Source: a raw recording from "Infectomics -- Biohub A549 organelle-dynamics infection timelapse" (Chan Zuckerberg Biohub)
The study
Live A549 human lung adenocarcinoma cells carrying a fluorescent organelle reporter are filmed on Mantis, a correlative label-free and light-sheet fluorescence microscope. The archive covers uninfected, Zika-infected and Dengue-infected cells; the movies listed with this marker are uninfected controls and Dengue virus at MOI 5.

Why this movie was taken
It is one uninfected control field (well B1; no virus or vehicle added) of a collection made to follow organelles over time with and without infection. It was not chosen for any event and may be uneventful. Top panel: light-sheet fluorescence, green = TOMM20 (mitochondria). A viral sensor (magenta) is listed, but this well shows only background there, so its cells appear to lack it. Bottom panel: label-free phase of the same field, one plane. 0.185 µm per pixel; 125 frames, 10 min apart, from 4 h to 24.67 h after the other wells were infected (taking the archive's 'hours post perturbation' as the first frame). Fluorescence is a projection that may not span the cells' whole depth, reduced in size, gamma 0.7, fixed contrast; the brightest parts can saturate. Bleaching, drift and focus are uncorrected. Other B1 fields may overlap this one.

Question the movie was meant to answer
How do the mitochondria (arrangement, shape, brightness) and the cells themselves behave over about 21 h without infection, as a baseline for the Dengue wells?

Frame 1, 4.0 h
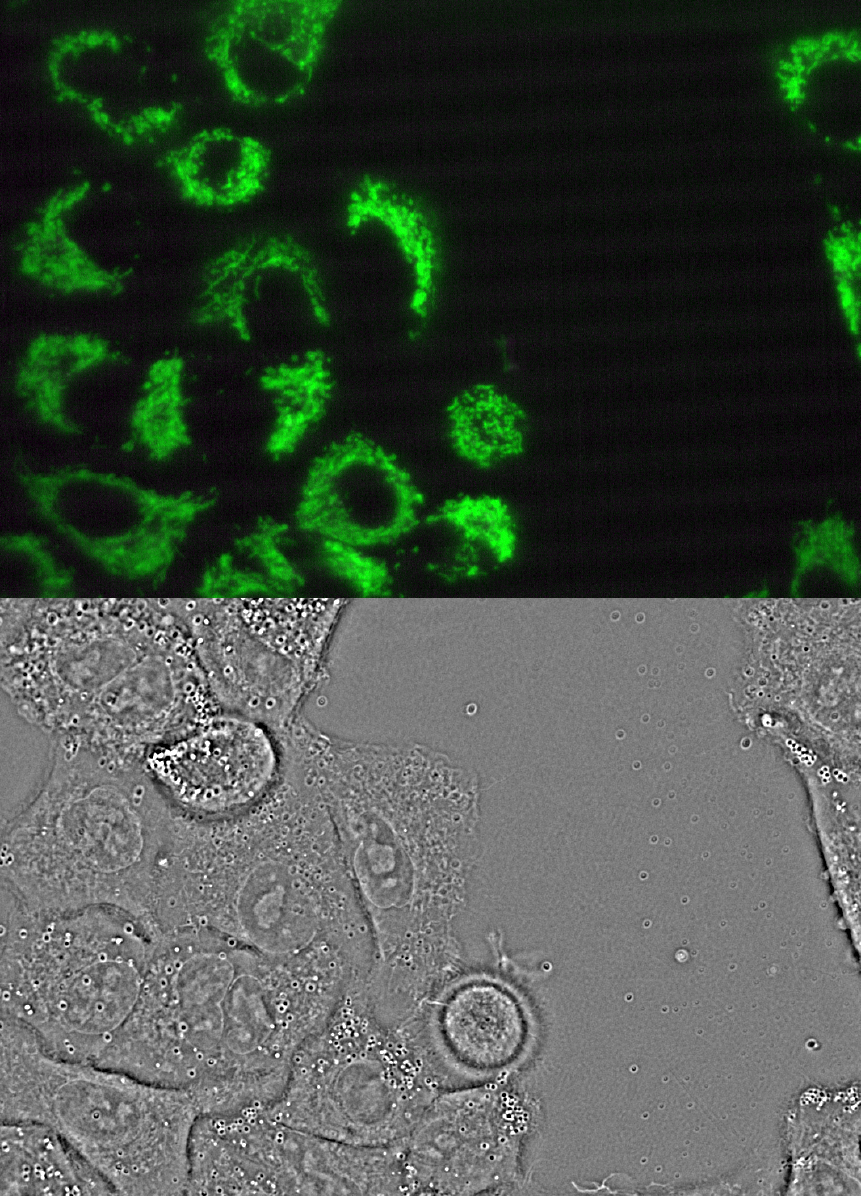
These A549 cells, a lung adenocarcinoma line of alveolar epithelial type, form an adherent sheet bordering a cell-free gap. TOMM20, a receptor of the outer-membrane import complex, marks their mitochondria, which supply ATP and act as a platform for antiviral signalling through MAVS. From other work, microtubule motors position mitochondria while fusion and fission set their length, and dengue can disturb this balance. These uninfected cells should show how much mitochondria vary through migration, crowding and division alone.

The sheet looks healthy: most cells are flat, with intact nuclei, prominent nucleoli and refractile granules that are probably lipid droplets or other vesicles. Mitochondria gather around the nucleus as rings or one-sided crescents, leaving the thin periphery nearly empty. The cell bordering the gap holds its crescent between the nucleus and its broad lamella, perhaps polarised toward open space. Network form already differs, from separate filaments in one interior cell to dense clumps in its neighbours.

At the sheet's edge, one cell has rounded up on retraction fibres, its mitochondria scattered as short pieces with no nuclear void, so it is probably in mitosis; detachment remains possible. A second rounded cell keeps a mitochondrial ring around a central void, so its state is less certain. Two close nuclei flanked by separate mitochondrial masses may be recent daughters or a binucleate cell.

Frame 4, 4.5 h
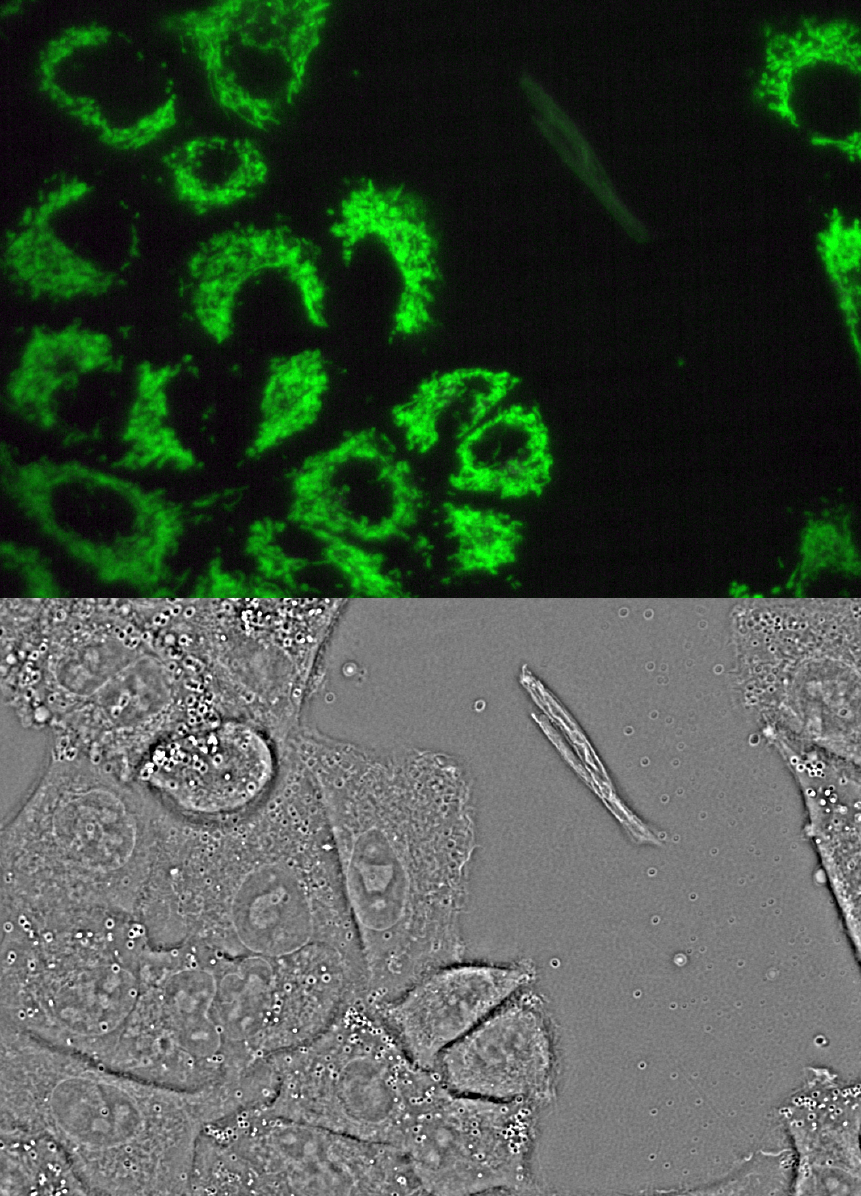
The rounded cell at the sheet's edge was in mitosis, now confirmed, and it completed cleavage within ten minutes: by 4.2 h two small rounded daughters sit side by side, probably pinched apart by an actomyosin ring. Both then respread quickly, elongating by 4.3 h and lying flatter and angular, pressed together, by 4.5 h. Each daughter inherits a share of the mitochondria, scattered as short pieces before division. These border a central void at 4.2 h, probably the re-forming nucleus, and then lengthen into filaments. In other cells, Drp1-driven fission eases at mitotic exit and fusion rebuilds the network, which fits here.

The second rounded cell keeps its mitochondrial ring and has not divided, so mitosis looks less likely.

Networks in several flat cells fill in together between 4.2 and 4.3 h, which suggests a focus shift; the sparse filaments noted earlier in one interior cell were probably partly a depth effect.

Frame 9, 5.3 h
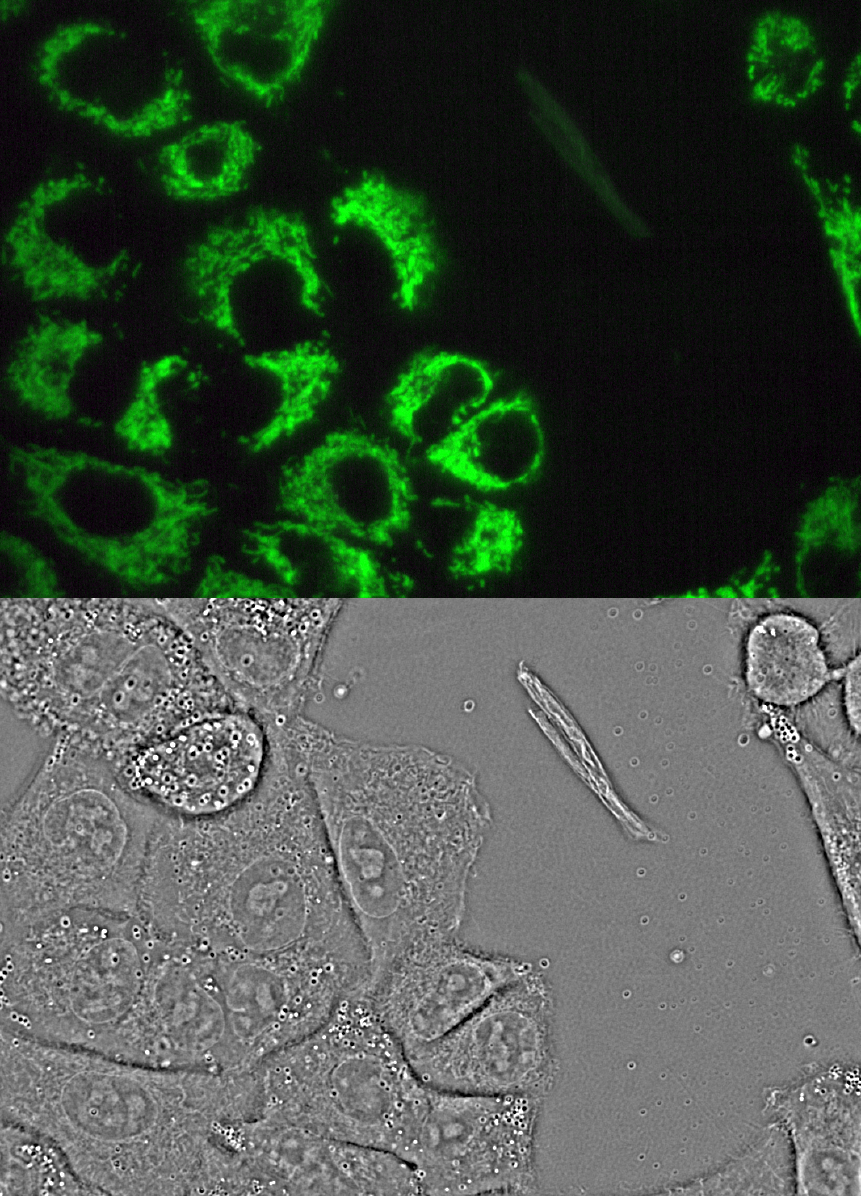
A second cell, on the far side of the gap, goes through mitosis. It is still flat at 4.7 h, draws in by 4.8 h and is a sphere by 5.0 h, probably as cortical actomyosin tightens and adhesions are released. By 5.3 h cleavage has produced two round daughters joined by a narrow neck, the second cut off by the field edge. Mitochondria in the visible daughter are short, dispersed pieces, as in the first division, so mitotic fragmentation and partitioning belong to this uninfected baseline.

The earlier daughters return toward interphase: they flatten further, nuclei with nucleoli become distinct, and their mitochondria border clear nuclear voids, denser on one side. This suggests that microtubule-based perinuclear positioning recovers within about an hour of cleavage.

The granular rounded cell keeps its mitochondrial ring without dividing; its granules now appear spread across it, through rearrangement or a different focal level. Other networks keep their perinuclear arrangement; their smeared look at 5.0 h is transient defocus.

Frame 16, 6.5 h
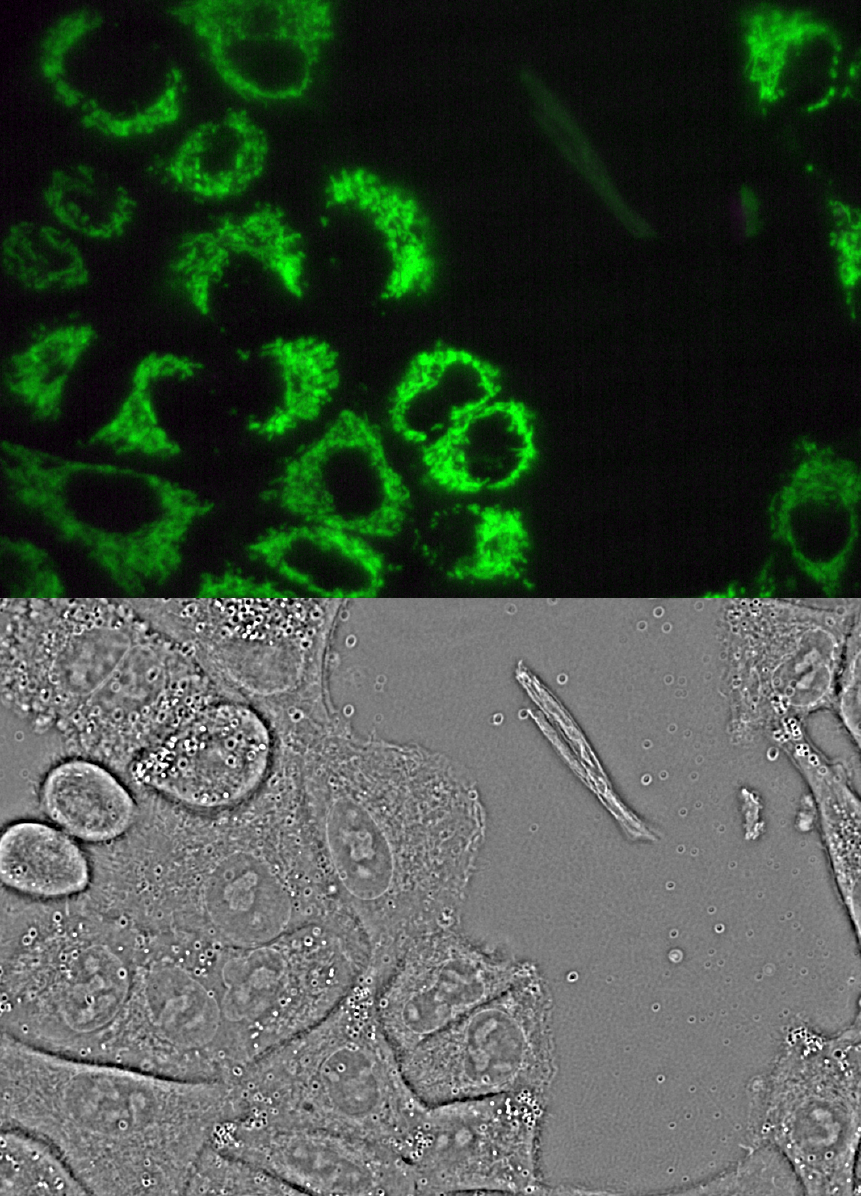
A third cell, inside the sheet at its left edge, divides, and this time the chromosomes show the stage. The cell is still flat with a visible nucleus at 6.0 h, contracts by 6.2 h, and is a sphere with a bar-like metaphase plate at 6.3 h. By 6.5 h it has cleaved into two daughters, so chromosome separation and cytokinesis took roughly ten minutes. Its mitochondrial crescent becomes a scatter of short pieces shared between both daughters; their dimmer TOMM20 may only reflect taller cells partly outside the projected depth.

The visible daughter of the second division flattens by 5.5 h. Its mitochondria gather densely on one side by 6.0 h, then border a clear nuclear void, repeating the recovery seen in the first pair. That first pair now has fuller mitochondrial rings.

The granular rounded cell still keeps its ring without dividing, and its granules are again one-sided, making prolonged mitosis unlikely. Interphase crescents largely persist; blurring at 5.7 h and thinning at 6.0 h reverse and probably reflect focus.

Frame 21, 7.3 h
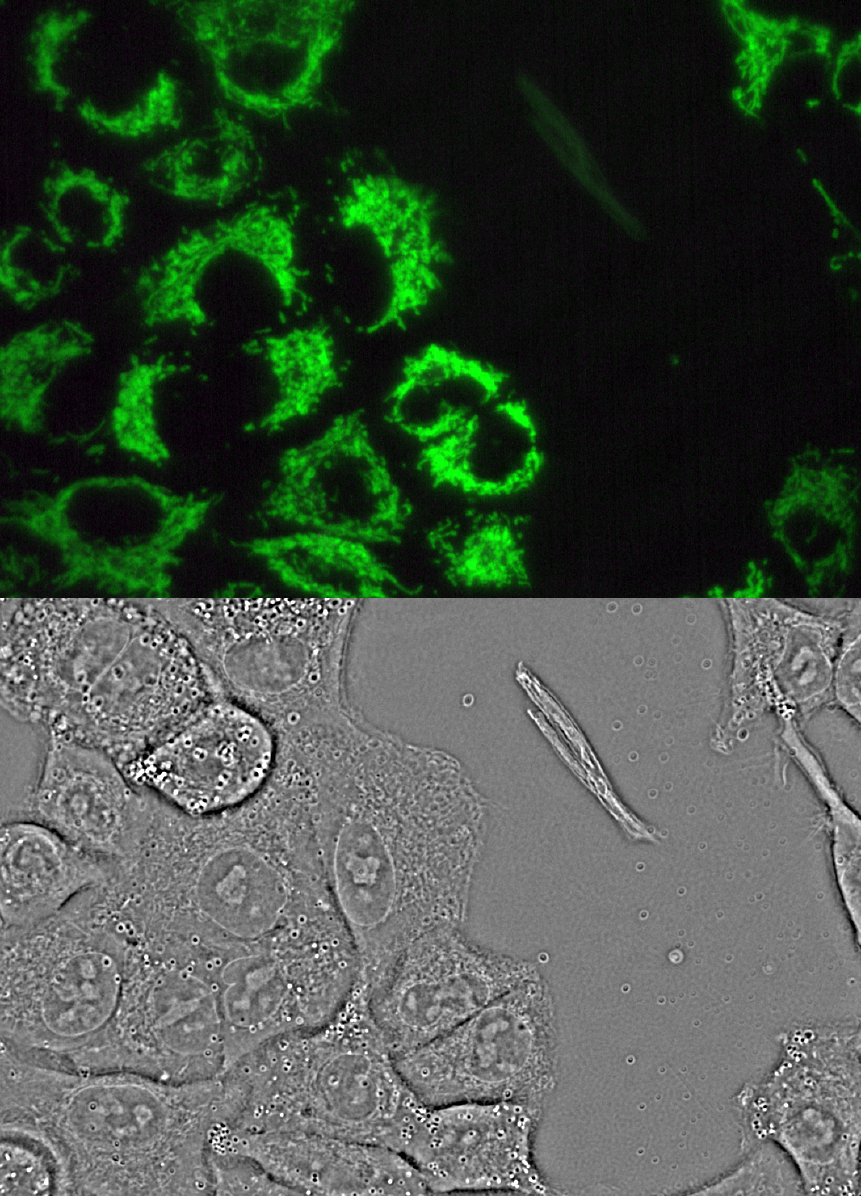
The third pair of daughters leaves mitosis on much the same schedule as the first. They become pointed by 6.7 h as they re-adhere, the upper flattens by 6.8 h, and both show nuclei by 7.0 h. Mitochondria scattered at 6.5 h line a clear void in the upper daughter by 6.8–7.0 h, and in the lower one form an incomplete, more filamentous ring by 7.3 h. Recovery of microtubule transport and fusion is a likely cause, though spreading also brings more of the network into one plane.

The first pair keeps remodelling: their mitochondria shift from even rings toward thicker masses on one side of each nucleus, approaching the interphase crescent.

Across the gap, the spindle-shaped cell narrows to a thin process, probably by tail retraction; TOMM20 there resolves into a few filaments aligned along the cell's axis.

The granular cell remains rounded and undivided. Established crescents persist, including the gap-edge cell's, whose lamella barely advances; the softening at 7.2 h is defocus.

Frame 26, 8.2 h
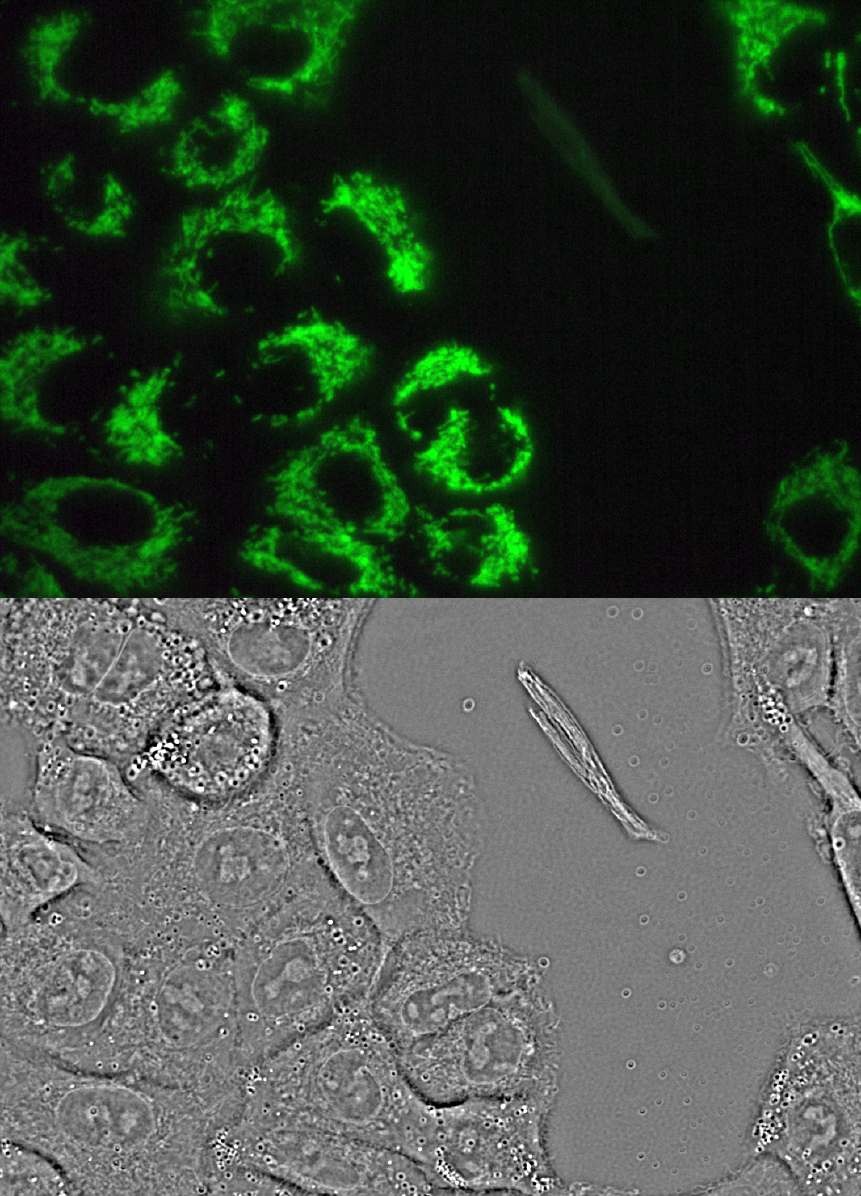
No new mitosis appears, and the sheet spends this interval sorting and respreading cells. The two close nuclei inside the sheet move apart, and a boundary becomes visible between them, so they belong to separate cells, possibly earlier daughters, and are unlikely to be one binucleate cell. As the right-hand nucleus shifts toward the gap, its mitochondrial mass curls over it into a crescent, probably because microtubules and the centrosome re-centre along with it.

Daughters from both dividing pairs in the sheet keep losing their even rings. The first pair's upper cell now has a dense cap on its outer side and few mitochondria facing its sister, and the third pair's rings open too. At the sheet's lower edge, a thick cell flattens from about 7.8 h; its compact TOMM20 mass opens around a visible nucleus, consistent with spreading without division.

Across the gap, the spindle cell's process thickens and carries a continuous mitochondrial strand by 8.2 h. The granular cell stays rounded. The gap-edge crescent's thinning at 8.2 h may be partly focus.

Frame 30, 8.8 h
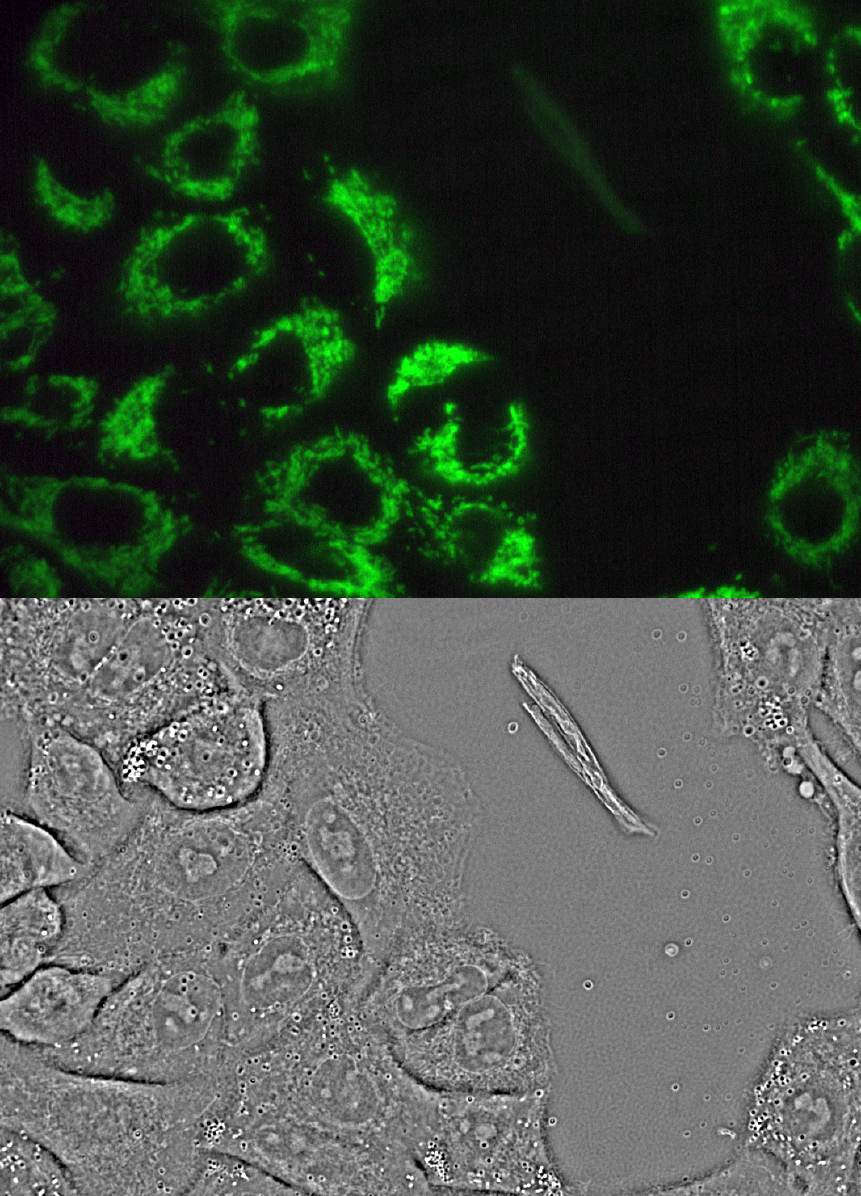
A fourth cell, in the sheet at its left edge, goes through mitosis. It is flat at 8.2 h, a full sphere by 8.5 h and still round at 8.7 h, with mitochondria ringing a clear centre, probably the spindle and chromosome region. By 8.8 h it has cleaved into two daughters already becoming angular. The upper one's mitochondria form a loose mesh, while the lower one's border a void.

The first pair of daughters now approaches the interphase layout: both concentrate mitochondria on sides facing away from each other, leaving the shared boundary nearly empty. The third pair's upper daughter likewise condenses its open ring into one crescent. The reverse also occurs: as an interior cell's nucleus shifts away from the gap, its mitochondrial arc slides around and closes into a ring by 8.8 h, so crescents are not fixed, although focus may contribute to the final closure.

The granular cell's pointed, granule-filled flank, which has come and gone since the recording began, is drawn out again by 8.3 h. The cell stays thick and undivided, so this fits a weak attachment that fluctuates more than a first step of re-adhesion.

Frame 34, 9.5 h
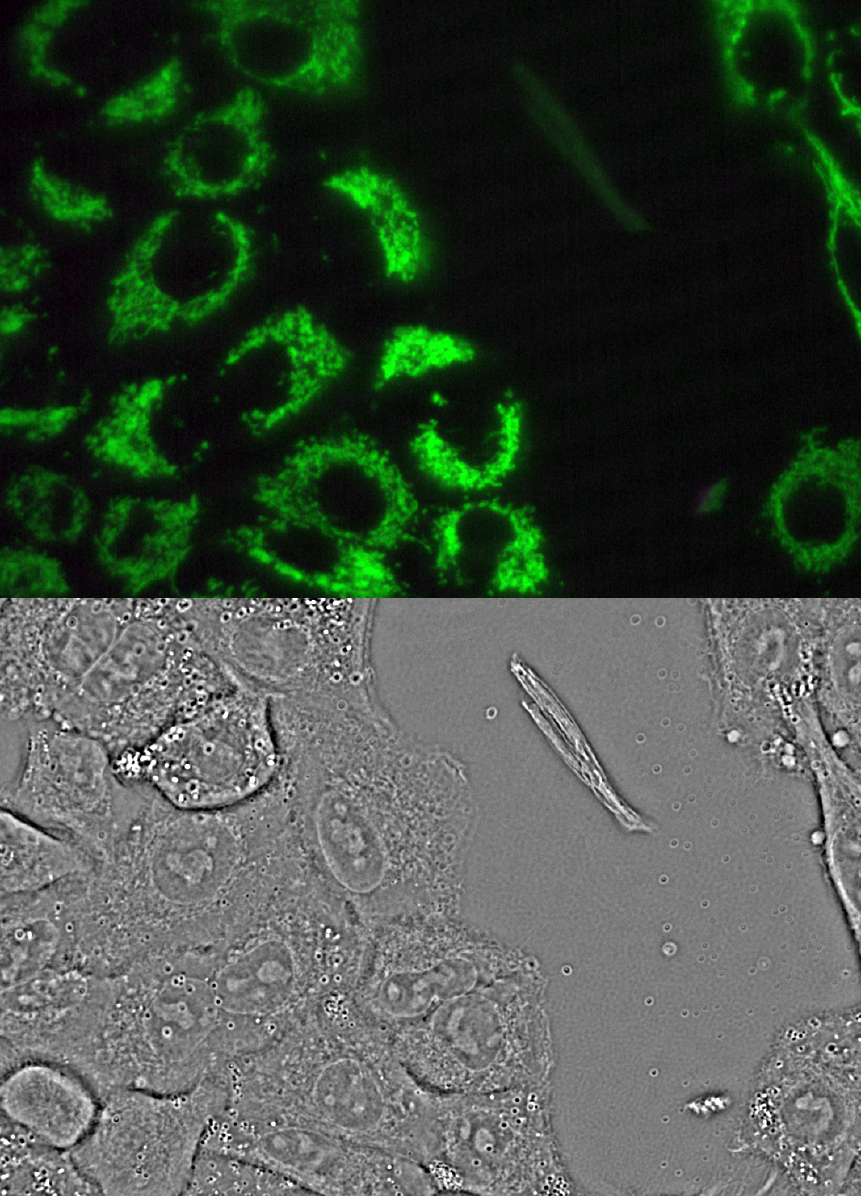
A fifth cell, a large flat one at the sheet's lower left, completes mitosis faster than the sampling can resolve in detail. It contracts by 9.0 h, is a sphere by 9.2 h and has cleaved by 9.3 h. TOMM20 captures the network's remodelling: long filaments around the nucleus at 8.8 h give way to short pieces, which at 9.2 h surround a slit-like clear centre, probably the spindle and chromosome region. Both daughters receive a share, but they respread unequally: by 9.5 h the right one is flat with a mesh around a void, while the left stays thick and dimmer.

The fourth pair flattens, and its lower daughter converts a ring into a one-sided band within about 40 minutes of cleavage.

The interior ring that had closed by 8.8 h reopens on one side as mitochondria gather opposite, perhaps following the microtubule-organising centre. Across the gap, the spindle cell's mitochondria form longer parallel strands. The gap-edge crescent persists, and the granular cell remains thick and undivided.

